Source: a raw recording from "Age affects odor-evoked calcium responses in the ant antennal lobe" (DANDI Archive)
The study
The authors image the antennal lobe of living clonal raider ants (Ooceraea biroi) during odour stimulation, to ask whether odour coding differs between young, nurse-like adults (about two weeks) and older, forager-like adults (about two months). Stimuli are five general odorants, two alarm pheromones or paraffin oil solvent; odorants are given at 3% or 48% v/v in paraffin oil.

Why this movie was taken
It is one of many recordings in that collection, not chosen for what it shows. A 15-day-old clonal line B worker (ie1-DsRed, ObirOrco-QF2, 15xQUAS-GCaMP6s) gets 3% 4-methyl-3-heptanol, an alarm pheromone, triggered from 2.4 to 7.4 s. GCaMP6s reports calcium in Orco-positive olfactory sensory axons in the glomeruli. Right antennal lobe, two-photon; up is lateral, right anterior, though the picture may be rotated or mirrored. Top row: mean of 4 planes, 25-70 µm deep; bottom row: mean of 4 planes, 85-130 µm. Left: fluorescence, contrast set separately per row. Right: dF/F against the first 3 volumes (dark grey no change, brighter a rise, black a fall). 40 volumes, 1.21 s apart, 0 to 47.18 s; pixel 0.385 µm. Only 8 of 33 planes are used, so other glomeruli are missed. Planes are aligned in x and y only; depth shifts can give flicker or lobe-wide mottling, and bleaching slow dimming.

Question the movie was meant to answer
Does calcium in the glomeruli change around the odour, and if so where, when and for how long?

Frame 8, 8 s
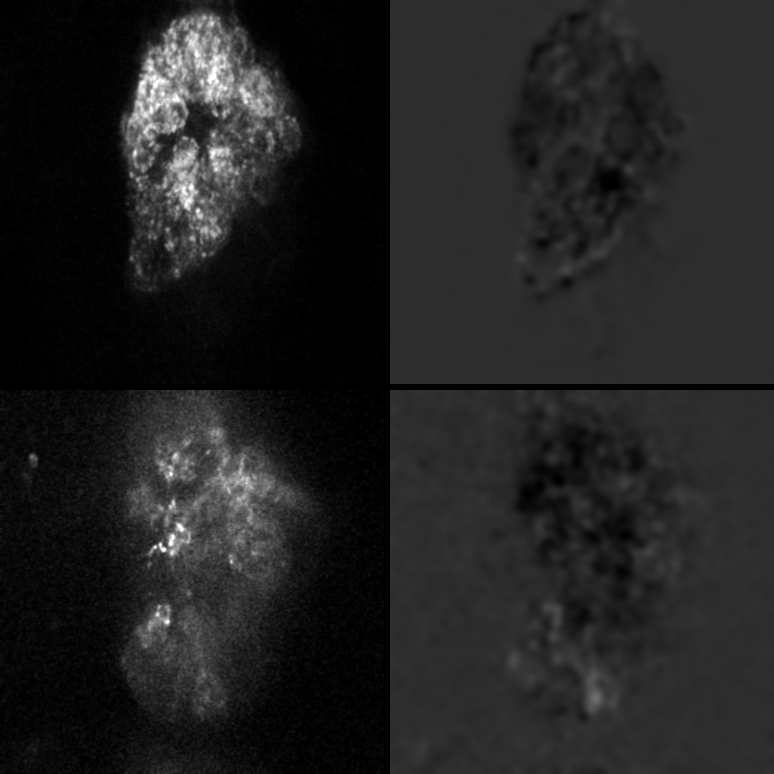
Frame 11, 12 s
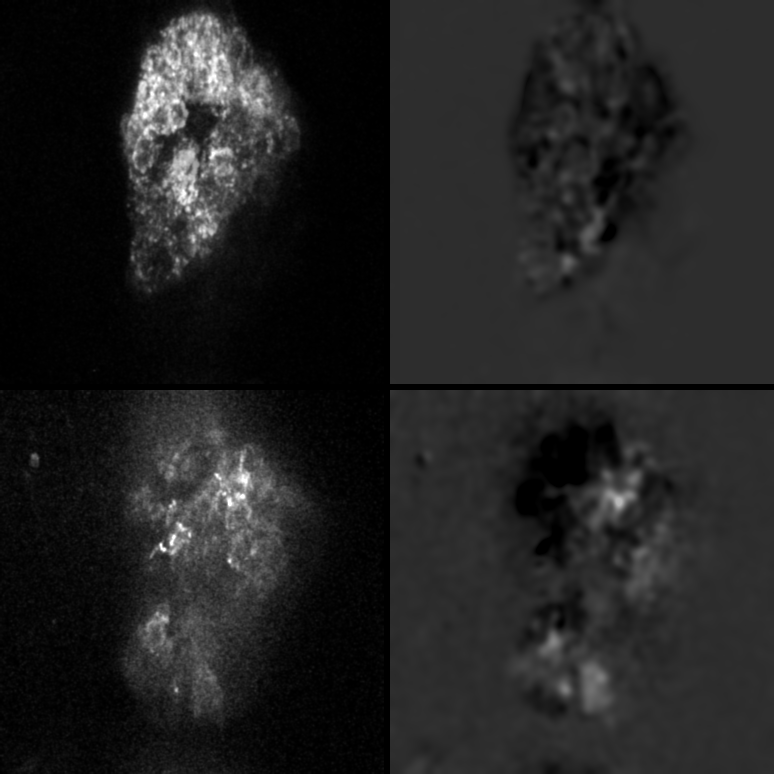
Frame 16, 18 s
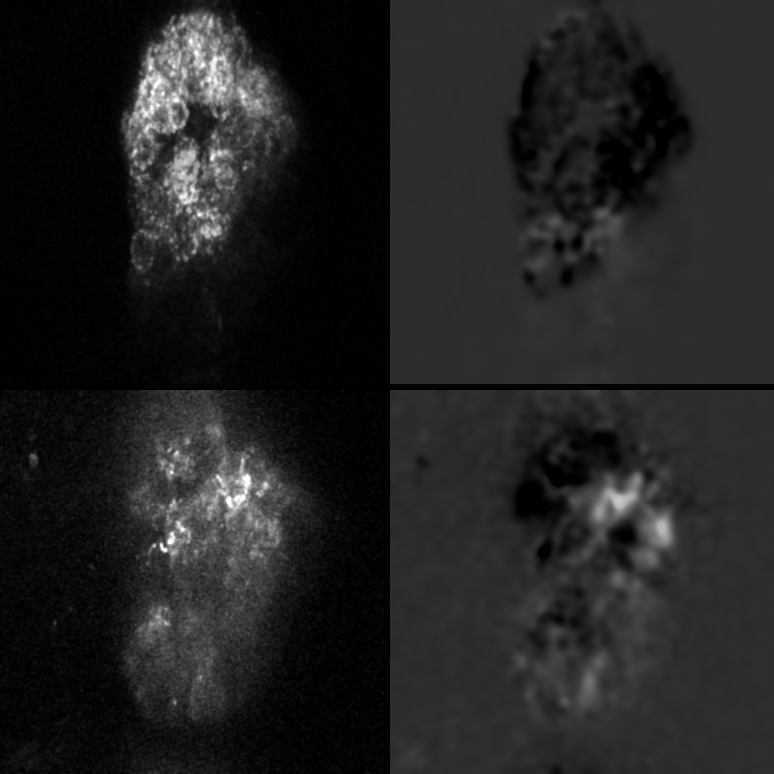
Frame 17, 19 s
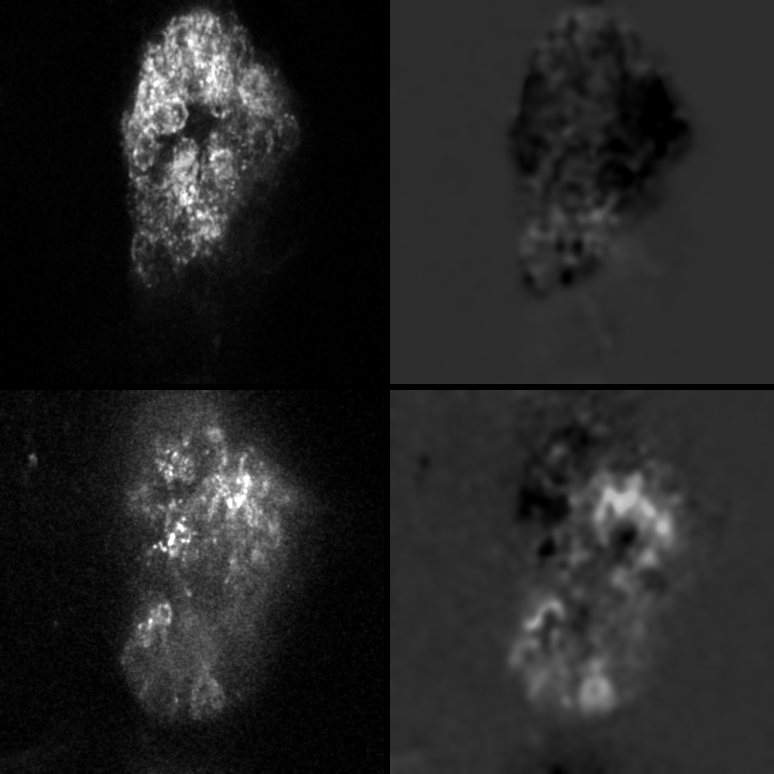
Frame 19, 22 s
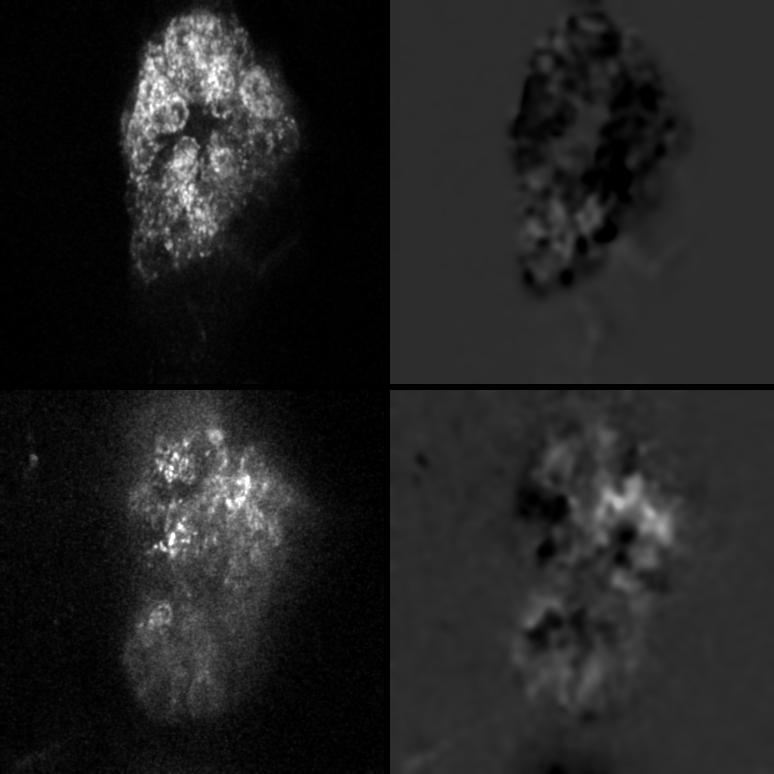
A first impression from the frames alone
Probable alarm-pheromone response in one medial site, beginning late and outlasting the odour trigger. Seen: a compact patch is at baseline at 6 s, about 30% above it at 7 s, and stays above it in every volume until about 22-24 s, although its outline changes. My notes record a rise at the matching place, from the same volume, in this ant's second recording with this odour and at a similar place in two other young ants, but not with propionic acid. Inference: pheromone-driven calcium entry in one glomerulus's sensory axons, lasting about 15 s after the trigger. Reported GCaMP6s decay is too fast to explain that alone, so lingering odour, adsorbed ligand or prolonged firing may contribute. The 4-5 s delay is unexplained and could be odour delivery. Motion changes its measured size, especially at 12 and 19 s.

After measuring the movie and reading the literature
Long, late alarm-odour response at one spot
In a young raider ant, one small spot at the inner end of the smell centre brightens about 5 seconds after an alarm odour is triggered and stays bright for about 14 seconds, with a similar response in all 4 recordings (3 ants) of this odour that were examined and none in the single same-ant recording with another odour; no odour-free control could be checked.

What could not be tested comes first: no solvent trial was available, all 33 planes could not be aligned in depth, and neither odour arrival nor clearance was measured. The finding is therefore an odour-associated brightening whose specificity and cause of persistence are open.

The sensory axons of an ant's antennal lobe end in about 500 glomeruli, few of which respond to alarm pheromone. At the medial tip of this young ant's lobe a small patch is flat through 6.0 s, jumps at 7.3 s, averages +0.48 over frames 9-14 and stays at or above +0.29 through frame 18. Divided by its surroundings it half-rises at 8.5 s and half-decays at 20.6 s. None of 241 distant sites reaches it.

Could averaging four planes of a moving brain produce this? Motion does alter its size: patch and surround flicker together (r = 0.66), and whole-movie motion regression halves it. But a motion model trained outside the response leaves +0.46 to +0.50, and frames matched for the state of the lobe leave +0.38 to +0.60. Motion as the main cause keeps about 8%.

It repeats in 4 of 4 heptanol movies, in 3 ants. In each, a site chosen on alternate frames and scored on the others beats all of 51-57 lateral windows; in the 1 propionic acid movie, 37 of 54 windows equal or beat it. Margins are narrow in main and rec_16035022, and in the latter whole-movie regression leaves almost nothing. The best site differs by about 21 pixels between the same ant's two trials, so 'one homologous glomerulus' is inferred (about 65%). Odour-evoked axonal calcium is about 88% likely.

The late start and long course are ordinary here. The authors state a 3 s delay, use frames 1-5 as baseline because responses were not typically detected earlier, define the peak as frames 9-14 and integrate to frame 40. The Fig. 3 caption describes alarm-pheromone time series at 48%; I could not see the figure, and the text read does not discuss persistence. Lingering odour and prolonged firing cannot be separated. Stimulus-outlasting calcium is known in ant projection neurons (PMC2841603) and fly ORN axons (PMC5960692).

Nearest paper opened: the source, PMC11265976. What is left is one 3% time course at an unassigned site: real, expected and of low interest.

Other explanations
1. Depth motion, or averaging of 4 planes 15 um apart, as the main cause (about 8%). For: shared flicker (r 0.66-0.84 for patch against annulus in the same ant's two heptanol trials at their main sites), mottling, moving best site, weak whole-movie residuals in rec_16035022. Against: step at frame 7 while the annulus stays flat, state-matched frames and off-response motion models leave an excess in 4 of 4 heptanol movies, and propionic acid in the same ant lacks the rise. Fluorescence at the same xy in the top panel also rises in main (+0.24) and in the same ant (+0.30), but also in propionic acid (+0.17), so it does not decide.
2. Solvent, airflow or mechanical response (about 4%). For: 0 solvent movies. Against: 1 of 1 propionic acid movie in the same apparatus has no sustained rise; authors report checking a constant baseline with paraffin oil in each ant.
3. Lingering odour as the main reason for the duration (about 50%). Untested; no arrival or clearance measurement is described in the Methods passages read.
4. Prolonged OSN firing or slow axonal calcium clearance, with indicator decay, as a substantial contributor (about 40%). Untested; prolonged ORN-axon signals exist in flies. Not separable from rival 3.
5. General odour response, not alarm-specific. Only 1 other odour at this dose was compared; the authors report 3-hexanone and isopropanol also activate alarm-sensitive glomeruli in young ants.

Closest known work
Nearest: PMC11265976 (opened; source). Same: ants, odour, indicator, sparse repeatable alarm glomeruli, analysis windows matching this latency and duration. Differs: captioned time series are at 48%, duration is not discussed in the text read, this site is not identified. What is left as new is only a description of one 3% medial-tip time course.

PMC2841603 (opened), Camponotus fellah. Same: antennal-lobe calcium returning slowly over several seconds after offset, some with a prolonged tonic part or a maximum after the stimulus. Differs: projection neurons, 1 s stimulus, general aliphatic odorants.

PMC5960692 (opened), Drosophila. Same: ORN-axon calcium classed as 'prolonged' outlasts PID-checked odour pulses. Differs: fly, GCaMP1.3, 10 s general odorants, most positive responses fall rapidly after offset.

PMC11449909 and PMC3414785 (not opened; search openings only): offset coding and signal termination in moth and fly.

Hart et al. 2023 on 90-day-old ants, cited by the source for PGb and PGa: not returned by the searches. A PMC id guessed from memory was not in the open collection, so it was not read.

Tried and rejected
Motion as sole cause: whole-movie regression weakens the signal (main +0.27 and +0.21; same ant +0.29 and +0.38; rec_16038652 +0.11 and +0.49; rec_16035022 +0.05 and +0.09), but it was fitted through the response itself. Trained off-response, an excess remains in 4 of 4. That model gave one false +0.30 in propionic acid.
Selection of the brightest site: split-frame choice with the same procedure in 51-57 overlapping lateral windows; 0 exceed the medial site in each of 4 heptanol movies, 37 of 54 do in propionic acid. The margin is small in main (0.58 vs 0.48) and rec_16035022 (0.54 vs 0.47), and alternating frames are not independent of slow drift.
Same coordinates across trials: main's site works in the second trial (+0.51 raw), the second trial's site barely in main (+0.18 raw, +0.03 ratio).
Propionic acid: sites matched to main -0.05 to -0.01; a site picked at the window edge showed a brief +0.45 raw at 8.5 s, sustained +0.05; best of 151-171-type dense medial sites +0.10 (171 sites).
Ratio ranking: medial site first in main and in rec_16041490, second in rec_16038652, third in rec_16035022; propionic acid has high sites elsewhere, up to +0.39 at (102, 164). Ranking alone proves nothing.
Top panel at the same xy: rises in propionic acid too (+0.17), not decisive.
Bleaching and saturation: wrong sign, or too few pixels.
Older-ant movie: site assignment uncertain, not counted.
Second cluster near (114, 224), also high in the same ant's second trial, not pursued.

